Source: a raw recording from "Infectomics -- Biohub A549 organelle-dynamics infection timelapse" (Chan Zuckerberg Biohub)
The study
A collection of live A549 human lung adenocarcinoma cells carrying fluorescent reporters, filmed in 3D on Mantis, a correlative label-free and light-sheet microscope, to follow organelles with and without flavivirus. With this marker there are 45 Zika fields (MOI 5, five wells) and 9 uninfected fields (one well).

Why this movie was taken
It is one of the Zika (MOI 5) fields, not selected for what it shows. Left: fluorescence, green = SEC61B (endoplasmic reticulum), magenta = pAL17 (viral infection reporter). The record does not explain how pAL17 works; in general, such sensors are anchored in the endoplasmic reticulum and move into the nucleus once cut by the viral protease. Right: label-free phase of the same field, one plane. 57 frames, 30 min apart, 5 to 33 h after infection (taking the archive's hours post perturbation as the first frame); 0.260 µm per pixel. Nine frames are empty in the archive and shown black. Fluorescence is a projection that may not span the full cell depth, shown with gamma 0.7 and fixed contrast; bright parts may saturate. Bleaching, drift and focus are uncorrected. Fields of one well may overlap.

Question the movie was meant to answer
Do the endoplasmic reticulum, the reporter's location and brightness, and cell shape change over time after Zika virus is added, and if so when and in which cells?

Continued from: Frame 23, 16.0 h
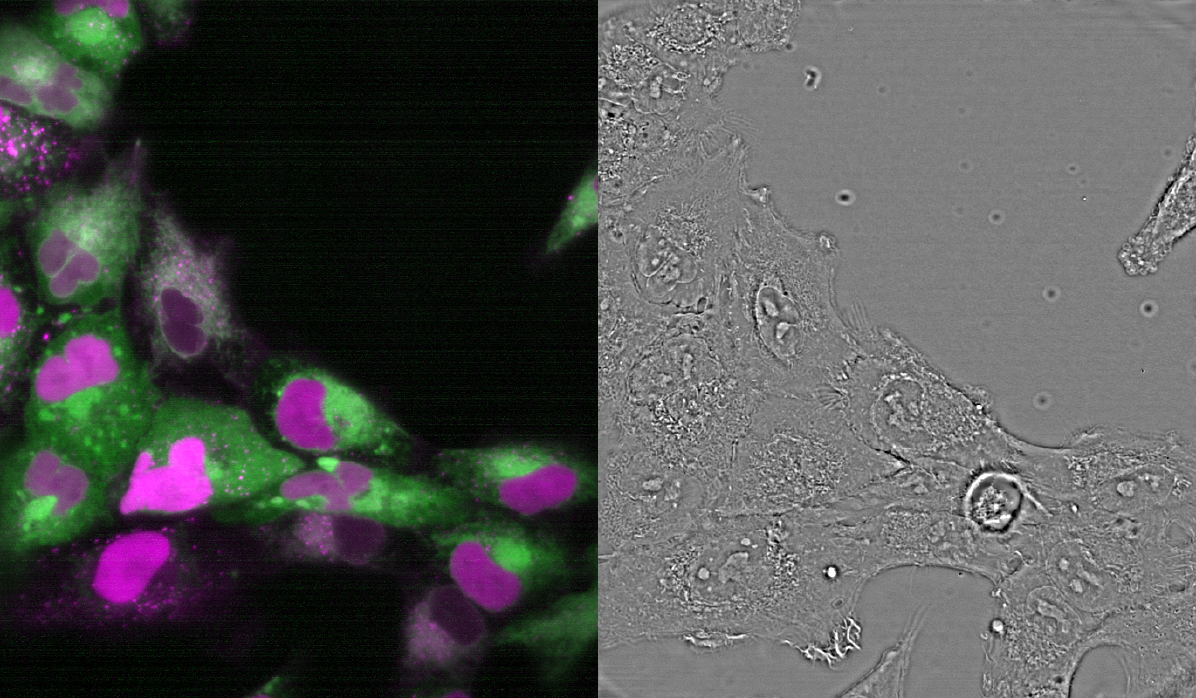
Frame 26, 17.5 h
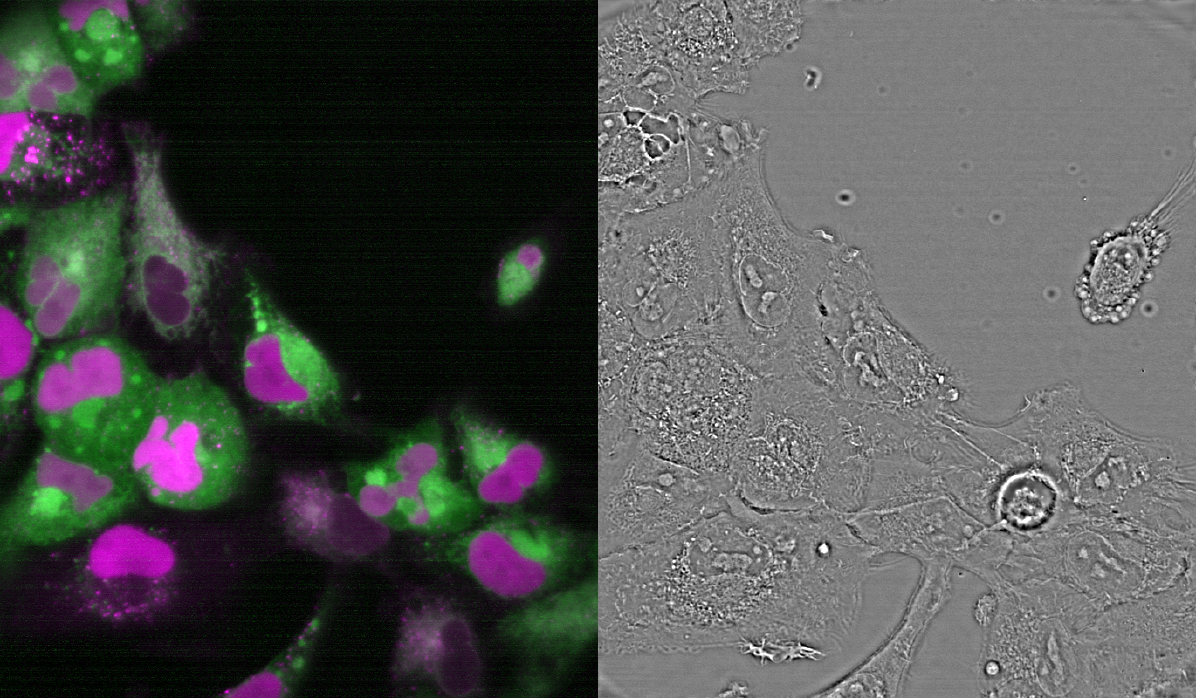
The third candidate, just above the SEC61B-poor cell, loses its long extension between 16.5 and 17 h and becomes compact. Its nucleus is squeezed into finger-like lobes but still sharply confines pAL17, so the envelope is not broadly open as in mitosis. Actomyosin contraction or loss of adhesion is probable; early cytopathic change is possible.

SEC61B-rich globules become more prominent in several cells. They bead along the lower central cell's tapering tail and multiply in the uppermost cell, and they also occupy the compacting elongated daughter, whose nuclear pAL17 is modest but has risen since its birth. In other work, Zika gathers scattered reticulum clusters that grow, merge and converge beside the nucleus as replication compartments (PMC10754076), which fits these globules; marker overexpression could also contribute.

Clear, bright-walled compartments develop in phase by the puncta-rich cell at the island's left margin. Zika causes vacuolation in other cells, but gaps between cells could look similar. An isolated cell crawls in, then by 17.5 h shrinks into a blebbed body on retraction fibres; its still-distinct nucleus leaves stress or early death more likely than metaphase.

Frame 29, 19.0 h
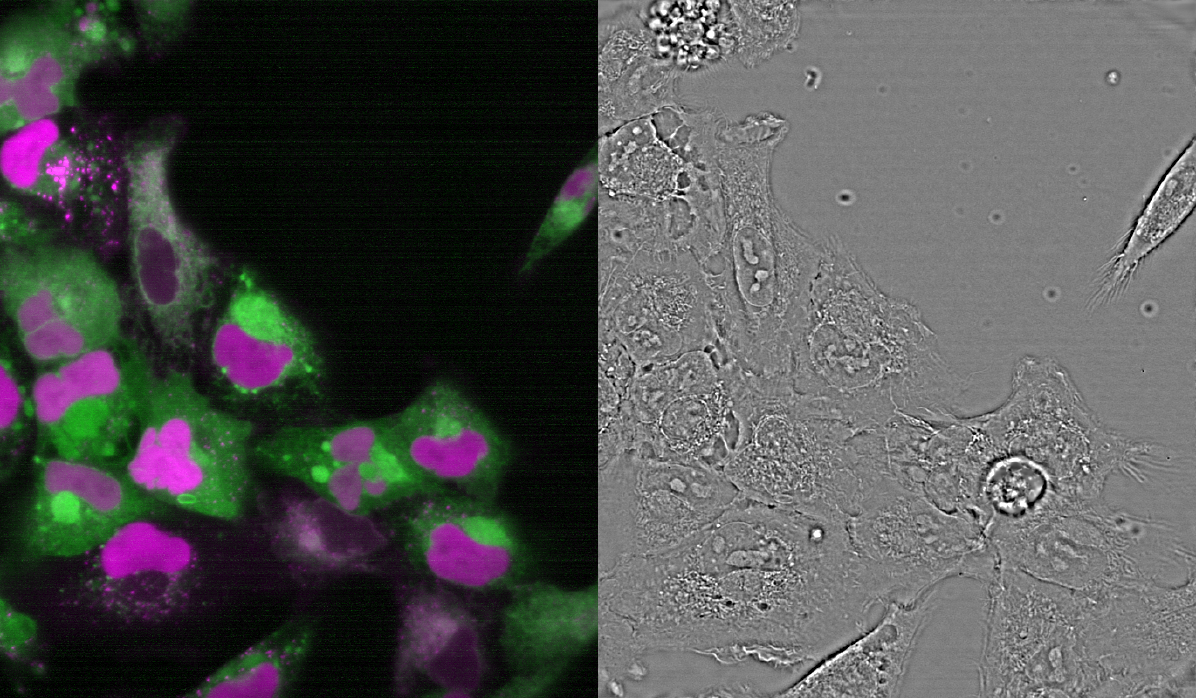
The uppermost globule-rich cell dies while two contracted cells recover. Still attached at 18 h, the uppermost cell breaks into a cluster of blebs by 18.5 h, with SEC61B scattered among separate fragments. That speed and form suggest apoptosis. Its SEC61B globules multiplied beforehand, so reticulum stress is a possible cause, but neighbours with similar globules survive and infection is unproven.

The isolated cell corrects the 17.5 h suspicion of early death: by 18.5 h it loses its blebs and elongates, then crawls away on retraction fibres with one intact nucleus. The third candidate also respreads into an angular cell, making reversible contractility likelier than terminal cytopathic change; its folded nucleus still confines pAL17.

The lower central cell retracts its beaded tail and gathers SEC61B into a rounder mass indenting its pAL17-rich nucleus. Centrosomal reticulum gathering or viral remodelling could explain this persistent partition. No additional nucleus clearly switches its reporter.

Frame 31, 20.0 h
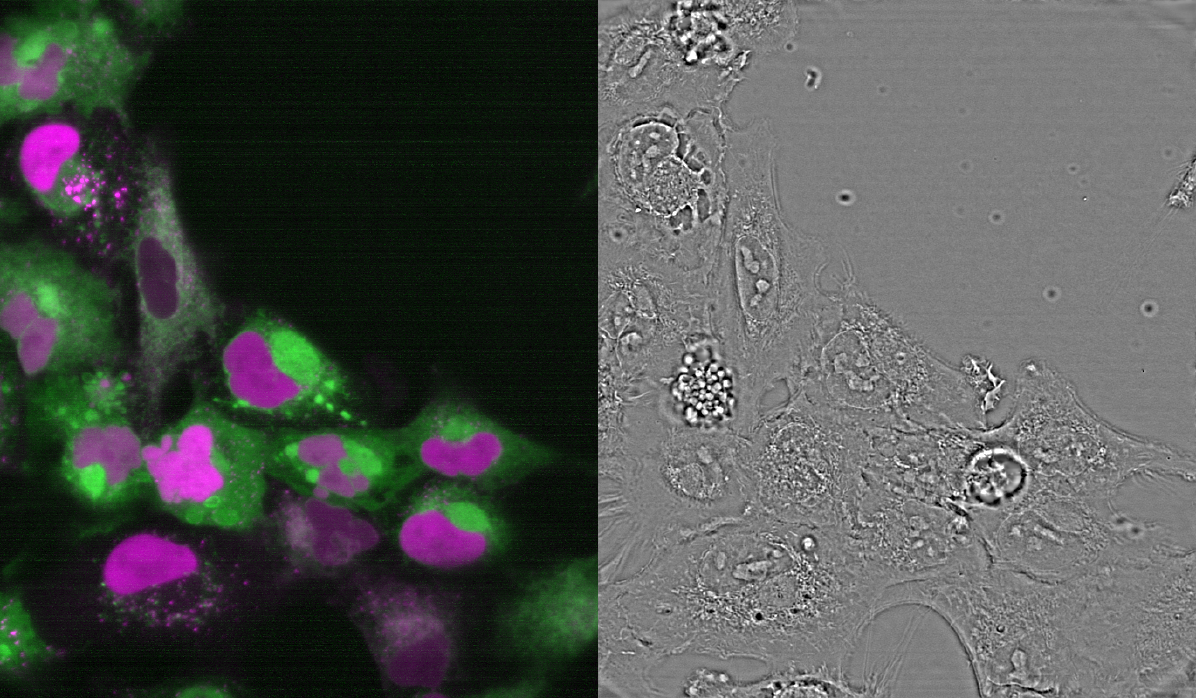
The first free-edge cell to shift its reporter now dies. That cell, pAL17-rich in its nucleus since 12 h, lies at 19 h between the pale, two-lobed cell and the third candidate, its two-lobed nucleus intact beside a dense SEC61B mass. By 19.5 h it has collapsed into a cluster of blebs, with SEC61B split among small bodies and pAL17 only in a few fragments. Apoptosis is probable. About 7.5 h separate the nuclear shift from collapse, an order expected if protease activity preceded a virus-induced death, though one sequence cannot prove it: the SEC61B-poor cell shifted earlier and survives. By 20 h the cell below shifts upward against the remains, probably helping close the gap.

The third candidate's finger-lobed nucleus still confines pAL17, while a small SEC61B-lined ring persists beside it and rounded SEC61B bodies appear near its lower margin by 20 h. Dilated reticulum or stacked membrane could explain these, from viral stress or marker overexpression. The elongated free-edge cell above keeps a meshlike reticulum and a pAL17-low nucleus, so responses remain cell-by-cell, with no clear new switch.

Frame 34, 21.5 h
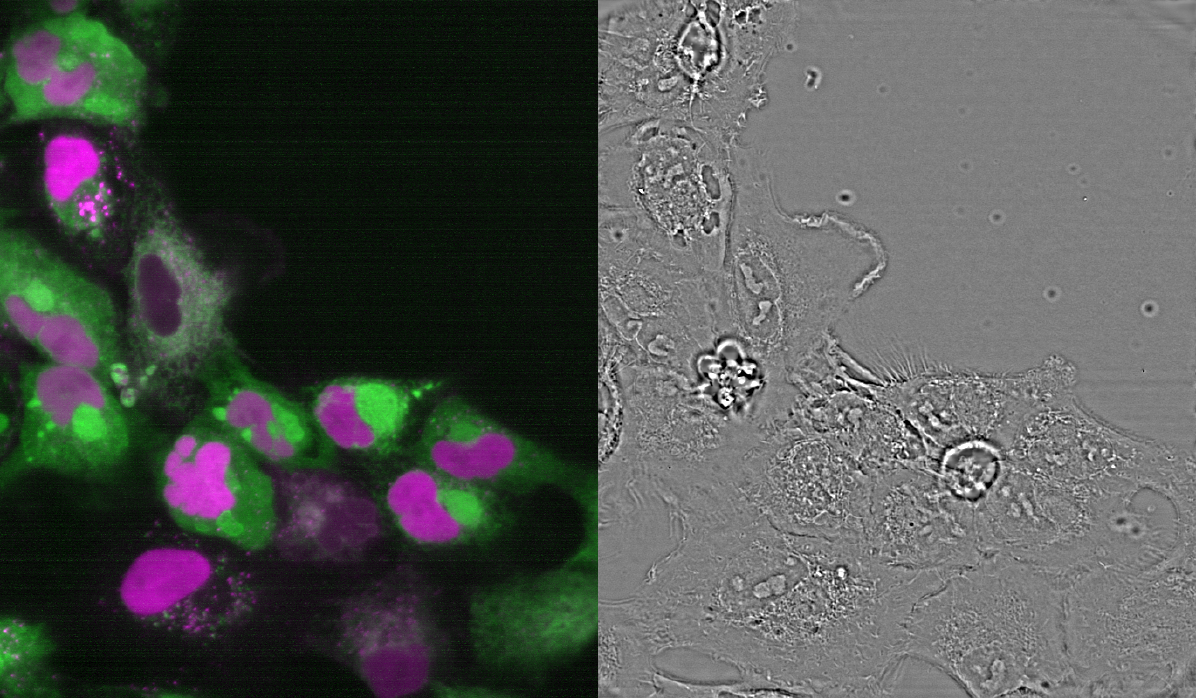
The free edge is being reorganised mainly by migration. The pAL17-low elongated cell turns toward bare substrate: a small ruffle at 20.5 h subsides, then by 21.5 h a broad lamella carries a long curled ruffle, with meshlike reticulum spreading in behind it. Repeated actin-driven protrusion argues against general motility loss. The lower central cell, with its dense SEC61B mass, moves along the margin, leaving fine, probably adhesive fibres, while the pale two-lobed cell extends a SEC61B-containing process toward the vacated space. The migrating cell's nucleus becomes smaller and more indented, yet still holds pAL17.

The third candidate's nuclear fingers change shape, one becoming nearly detached in outline, but pAL17 stays confined. The nearby corpse loses most of its fluorescence and simplifies into fewer blebs, consistent with membrane leakage or partial clearance.

Near the lower edge, one nucleus, a daughter of the cell that survived beside the first corpse and divided at 14.5 h, now exceeds its fading cytoplasm in pAL17. If this persists, it would suggest cleavage after division, though focus could contribute.

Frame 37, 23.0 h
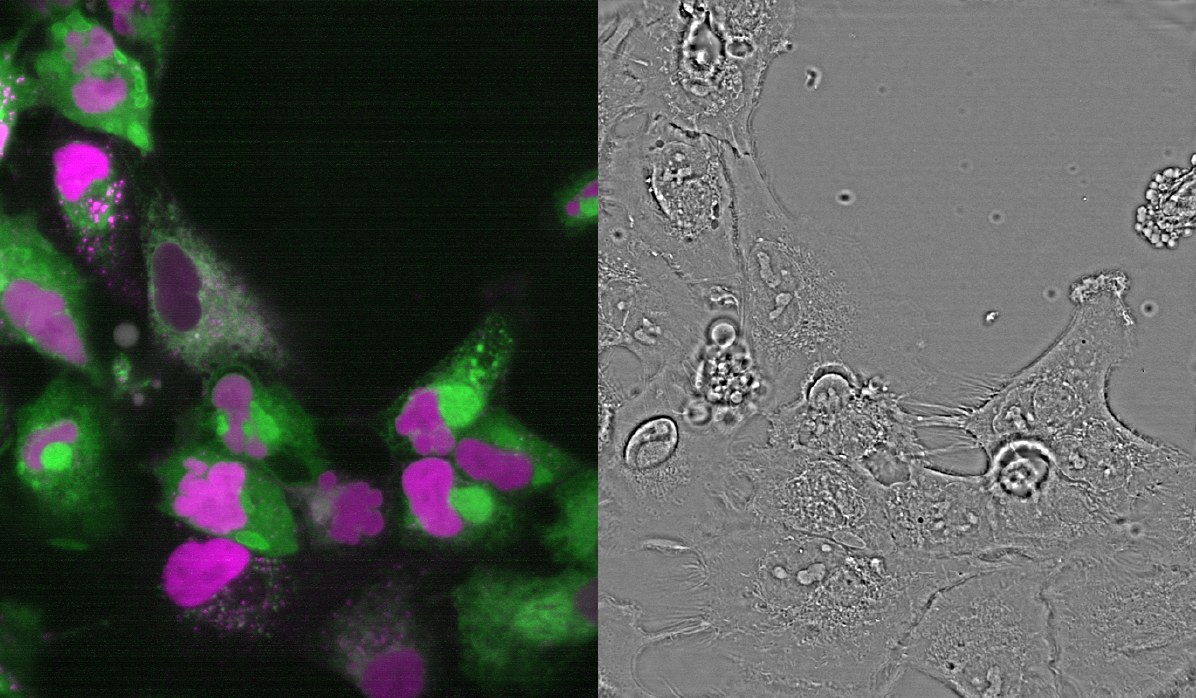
The second daughter of the 14.5 h division now probably releases its reporter. Its nucleus barely exceeds its cytoplasm in pAL17 at 21.5 h, but stands out by 22 h and persists as a flower-lobed nucleus while the diffuse cytoplasmic signal shrinks to a compact patch. Cleavage is plausible, although nuclear compaction could concentrate the fluorescence. Its sister near the lower edge keeps a pAL17-rich nucleus, strengthening that earlier candidate.

The lower central cell, an early switcher, pushes SEC61B globules into a lengthening process tipped by a ruffle. As its cell group pulls away from the elongated daughter, a gap opens, spanned by taut, probably adhesive strands. The upper, pAL17-low free-edge cell's curled ruffle subsides and its reticulum spreads.

The nearby corpse swells into smooth, dim spheres, consistent with secondary membrane failure. A blebbed cell enters from the bare area, retaining nuclear pAL17; given the earlier recovery from blebbing, its death remains unproven.

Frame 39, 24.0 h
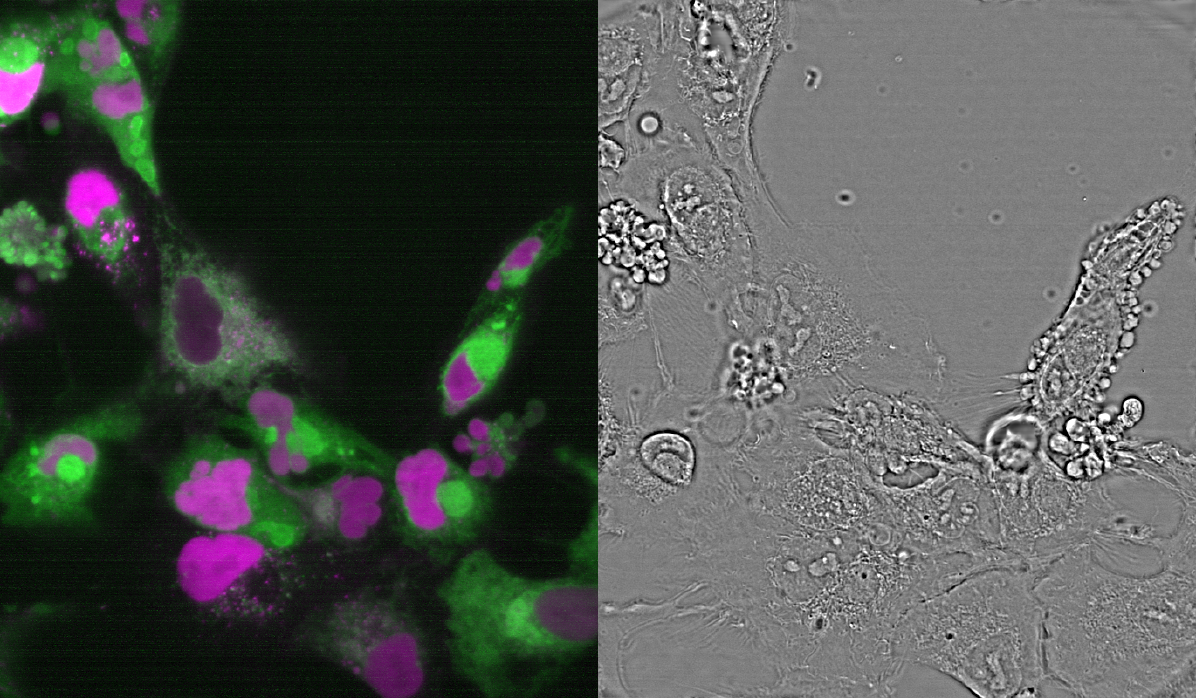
Two cells die within the same half hour, both with nuclear pAL17 beforehand. At 23.5 h the broad, SEC61B-rich cell beside the old corpse, a daughter of the 13.5 h division, still has an intact, clefted nucleus. By 24 h it is probably the compact cluster of SEC61B-lined blebs with little pAL17, next to the space it vacated. Meanwhile a pAL17-rich nucleus beside the lower central cell gives way to separate pAL17-containing bodies amid blebs, consistent with apoptotic nuclear fragmentation. Virus-induced death is plausible at this stage, but cells with stronger nuclear pAL17 survive, so reporter level does not predict death.

The lower central cell abruptly detaches from the dying neighbour and from the SEC61B-rich cell of the former neighbouring island, narrowing into a bleb-fringed strip that meets the incoming blebbed cell. Both retain distinct nuclei, so actomyosin contraction after lost adhesion is possible, as is early death.

The uppermost surviving cell's tapering tail contains SEC61B-rimmed compartments, probably dilated reticulum. The free-edge cell keeps its mesh and pAL17-low nucleus.

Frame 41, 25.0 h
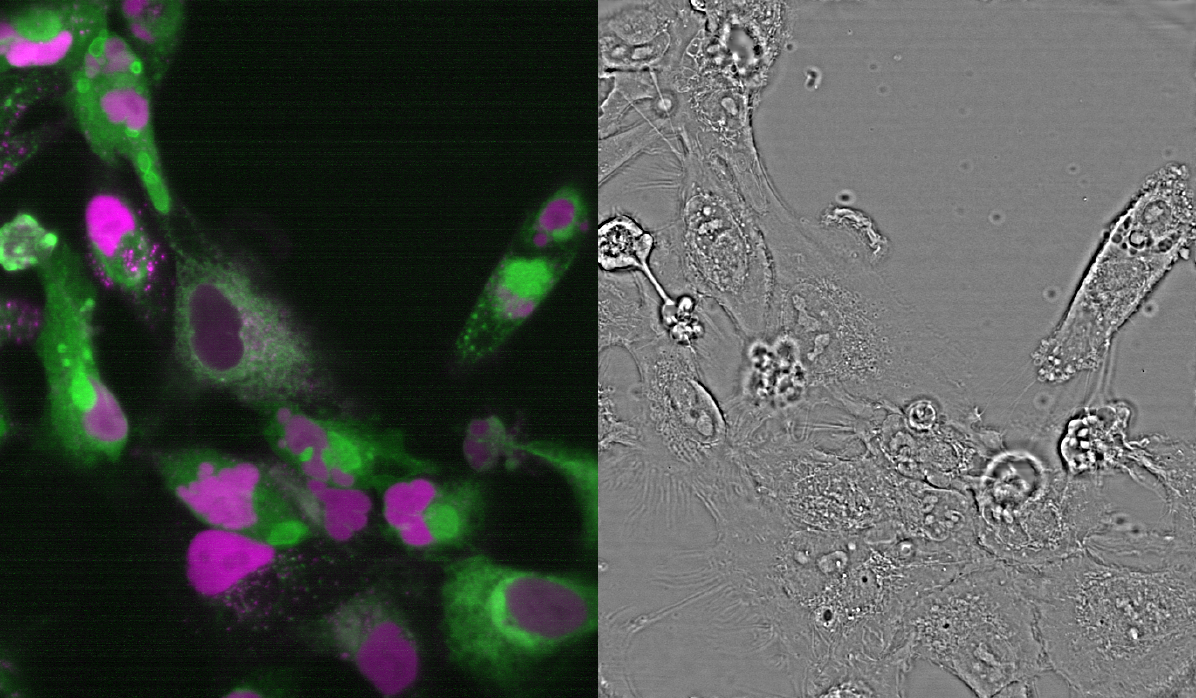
The blebbed pair that broke away from the island recovers rather than dying. The cells are compact and bleb-fringed at 24.5 h, but by 25 h they have re-elongated with mostly smooth margins, so the blebbing was probably reversible contractility after lost adhesion. One nucleus disappears at 24.5 h and only a dim patch returns beside the SEC61B mass, perhaps because the cell lifted out of the imaged depth.

The SEC61B-rich corpse, by contrast, splits into two bleb clusters joined by a thin strand, consistent with apoptotic disassembly. The cell below spreads, then extends toward it. Its crescent nucleus opens into a smooth oval at the rear, with the SEC61B mass ahead, as expected for a centrosomal region leading migration. Its SEC61B beads may be its own globules or corpse fragments.

The other corpse's pAL17 fades, suggesting leakage. SEC61B-rimmed compartments become more distinct in the uppermost cell, supporting dilated reticulum. The free-edge cell ruffles again and stays pAL17-low; no nucleus newly switches.

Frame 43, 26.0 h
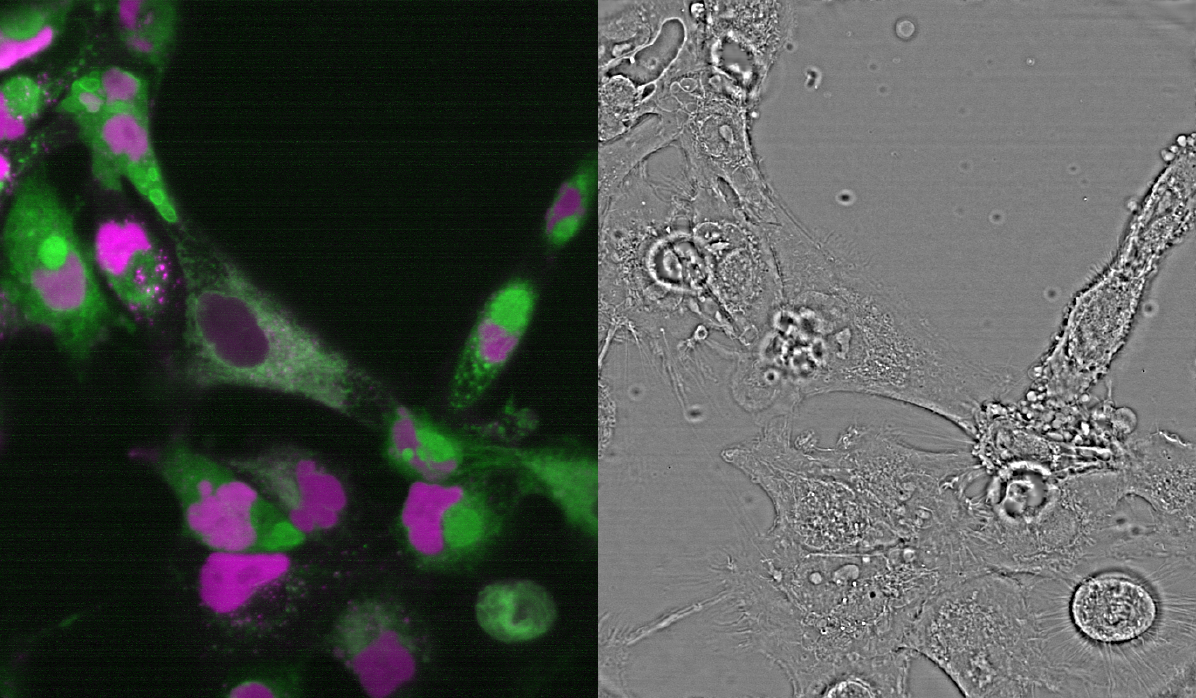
A reticulum-rich cell near the lower margin has probably entered mitosis. At 25 h its oval nucleus holds moderate pAL17; by 25.5 h that signal is lost while SEC61B still outlines the nuclear region, and by 26 h the cell is a sphere on radial retraction fibres with a dark central zone. Release of soluble reporter as the envelope becomes permeable explains this order, so some cells can still enter division this late.

The cell below the SEC61B-rich corpse retracts its rear by 25.5 h, then spreads around a rounder SEC61B mass. The corpse loses its fluorescence, and a refractile body now overlies this cell; engulfment is possible but unproven.

Beside the fading corpse, a lobed-nucleus cell contracts into a blebby body, opening a gap beneath the free-edge cell, whose margin tautens. Within the recovered pair, the dim nucleus is distinct again, supporting displacement out of depth. No nucleus clearly switches.

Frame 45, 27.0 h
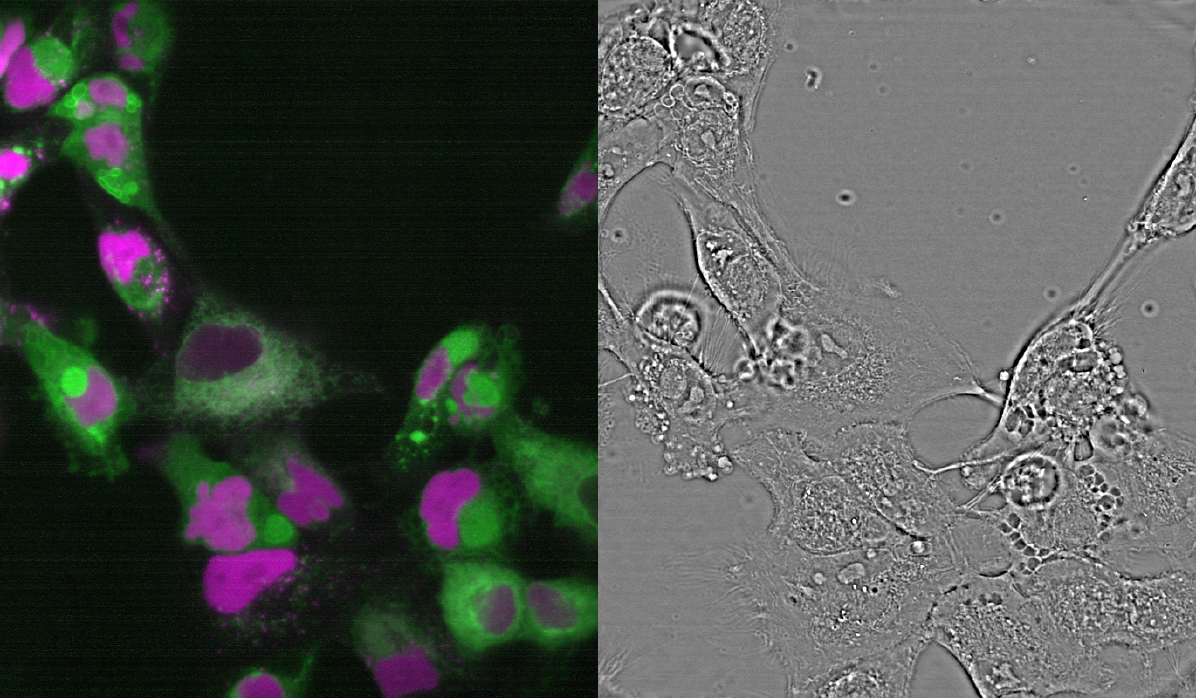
The reticulum-rich cell completes mitosis, confirming the 26 h call. By 26.5 h the sphere has become two SEC61B-rich daughters, and by 27 h both have flattened, with nuclei regaining moderate pAL17. Because the mother's nucleus held similar signal before rounding, re-import through rebuilt envelopes explains this without new cleavage.

The cell with the round SEC61B mass pushes out a process by 26.5 h, then moves after it, ending narrow and blebby-fronted with its mass intact. The refractile corpse trails at its rear, making surface attachment likelier than completed engulfment. The free-edge cell shortens its tail and turns its still pAL17-low nucleus, probably as tension is released.

The escaped, globule-rich cell comes to lie beside the blebby lobed-nucleus cell, stretching its link to its partner into a thin tether. Below them, a cell with a pAL17-rich nucleus and dense SEC61B mass begins to vacuolate: small clear spots at 26.5 h become a chain of compartments by 27 h. Thin SEC61B strands outline matching dark holes, so the compartments are probably intracellular, as in Zika-type vacuolation, though SEC61B cannot show whether they are reticulum.

